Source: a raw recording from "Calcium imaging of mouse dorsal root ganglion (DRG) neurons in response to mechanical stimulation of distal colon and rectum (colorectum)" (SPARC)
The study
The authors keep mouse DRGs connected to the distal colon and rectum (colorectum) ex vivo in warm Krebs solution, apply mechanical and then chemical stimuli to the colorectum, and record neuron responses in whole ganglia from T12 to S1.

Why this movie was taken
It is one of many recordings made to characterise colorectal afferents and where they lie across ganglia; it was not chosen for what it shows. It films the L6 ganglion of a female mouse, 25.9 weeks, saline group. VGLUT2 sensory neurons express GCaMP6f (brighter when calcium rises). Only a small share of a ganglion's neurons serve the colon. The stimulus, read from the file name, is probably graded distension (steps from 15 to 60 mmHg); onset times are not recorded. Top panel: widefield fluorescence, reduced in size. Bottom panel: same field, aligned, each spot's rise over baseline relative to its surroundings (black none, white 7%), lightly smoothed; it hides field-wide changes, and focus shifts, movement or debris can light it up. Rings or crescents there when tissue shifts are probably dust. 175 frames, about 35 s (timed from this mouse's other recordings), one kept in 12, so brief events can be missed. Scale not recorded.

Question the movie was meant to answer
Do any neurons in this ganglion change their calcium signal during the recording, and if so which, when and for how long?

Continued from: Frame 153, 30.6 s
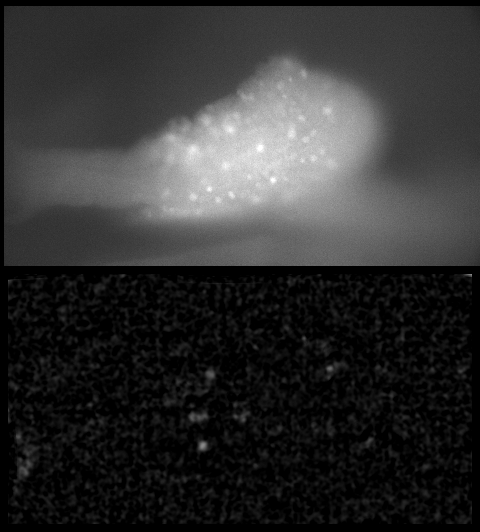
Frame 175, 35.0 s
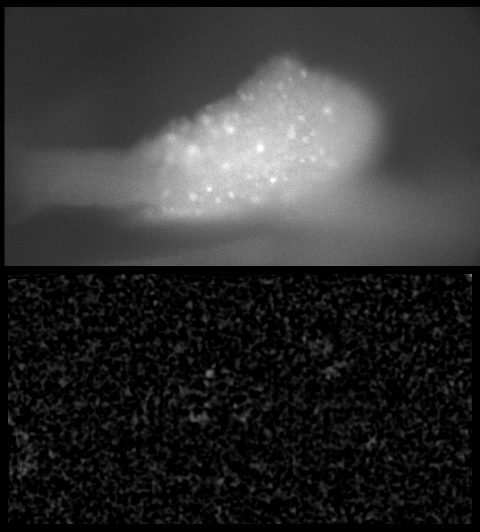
The possible new neuron on the axon-bundle side of the lower mid-ganglion stops firing and clears its calcium. Its GCaMP6f spot is already weaker by 31.4 s, fades further at 32.0 s and is lost by 32.8 s, so the response lasts about 2–3 s. Its soma falls back by the same few percent in the raw fluorescence. A smooth rise and fall in place while patches near the bundle hold steady supports a short run of spikes, not displacement.

The ganglion stays near one position and makes no further outward jump, and no neuron mounts another strong response. The second neuron shows only a brief, weak signal at about 33.8–34.4 s, perhaps a single spike. The first and lower neurons stay silent. The third fades by 32.0 s, returns weakly at about 32.6–33.2 s and ends diffuse, so a little spontaneous firing and slight displacement may both contribute.

The recording therefore ends in near-quiet, with the strong, sustained responses of the second and lower neurons confined to the periods when the ganglion was held displaced and the second or so after. That pattern favours distension-evoked firing for those cells, while the first neuron's bursts look spontaneous or contraction-driven. Without recorded pressure this remains an inference.

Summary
Each DRG neuron has one axon linking the periphery to the spinal cord. When spikes invade its soma, calcium enters and GCaMP6f brightens; pumps and indicator release then restore baseline over one to two seconds. Most of this L6 ganglion stayed quiet.

The ganglion was displaced four times, at about 4.6–9.6, 11.3–16.2, 17.7–22.6 and 24.3–29.3 s. These match the 5 s steps of 15, 30, 45 and 60 mmHg used in this kind of preparation (PMC6513768), and the same four pulses recur in three other recordings of this ganglion. Distension probably tugged on the ganglion, so the movement is a likely stand-in for the unrecorded stimulus.

A first neuron was fading at 0 s, fired weakly at 5.0 s, strongly from 10.1 s and again from 15.3 s, then fell silent. A second responded after displacements two, three and four (about 12.1–17.7, 18.1–24.3 and 24.7–27.6 s). A third, beside a bright soma, rose at similar times, and a fourth, weak one mainly at 13.5–17.5 s. A lower mid-ganglion neuron fired weakly at about 18–21 and 21.7–23.3 s and strongly at 24.5–30.6 s. A cell on its axon-bundle side responded weakly at 30–32.8 s. Position or focus explains the signals near the axon bundle.

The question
Yes. Three neurons change convincingly: the first, the second and the lower one. The third is probable, because it rose and fell gradually while the ganglion was still, though displacement adds to it. The fourth and the 30–32.8 s cell are weaker (about 4%) but brighten in the raw fluorescence. Larger events last about 2–6 s. The second and lower neurons, and probably the third, are most likely distension-sensitive: they rose within about a second of a displacement and cleared around its end. None of the three responded to the first, smallest displacement, as expected of high-threshold afferents if pressure rose in order. The first neuron did not follow the steps. Pressure is not recorded, so the link is an inference, and skipped frames blur the timings.

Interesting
1. The lower neuron was recruited late: weak in the third displacement, strong in the fourth. This could mean graded coding of pressure near threshold or sensitisation by earlier steps. In one other recording of this ganglion the same site already responds strongly from the second step, so its threshold is not fixed or the optical sensitivity differs. I am confident of the size difference, not its cause. Randomised pressure steps with recorded trigger times would separate these.

2. The second neuron's peak was about 12–13% in the second and third displacements but 8% in the fourth, and it declined within the last two while the ganglion stayed displaced. Adaptation of the ending or spike failure before the soma could explain this; confidence is moderate. Longer holds with longer rests, and nerve recording alongside imaging, would test it.

3. The first neuron's onsets, at about 5.0, 10.1 and 15.3 s, are about 5 s apart and out of step with the displacements, then stop. An intrinsic rhythm or gut contractions are possible, but three onsets are few. Recording pressure alongside, then blocking conduction between gut and ganglion, would show whether the rhythm comes from the gut.

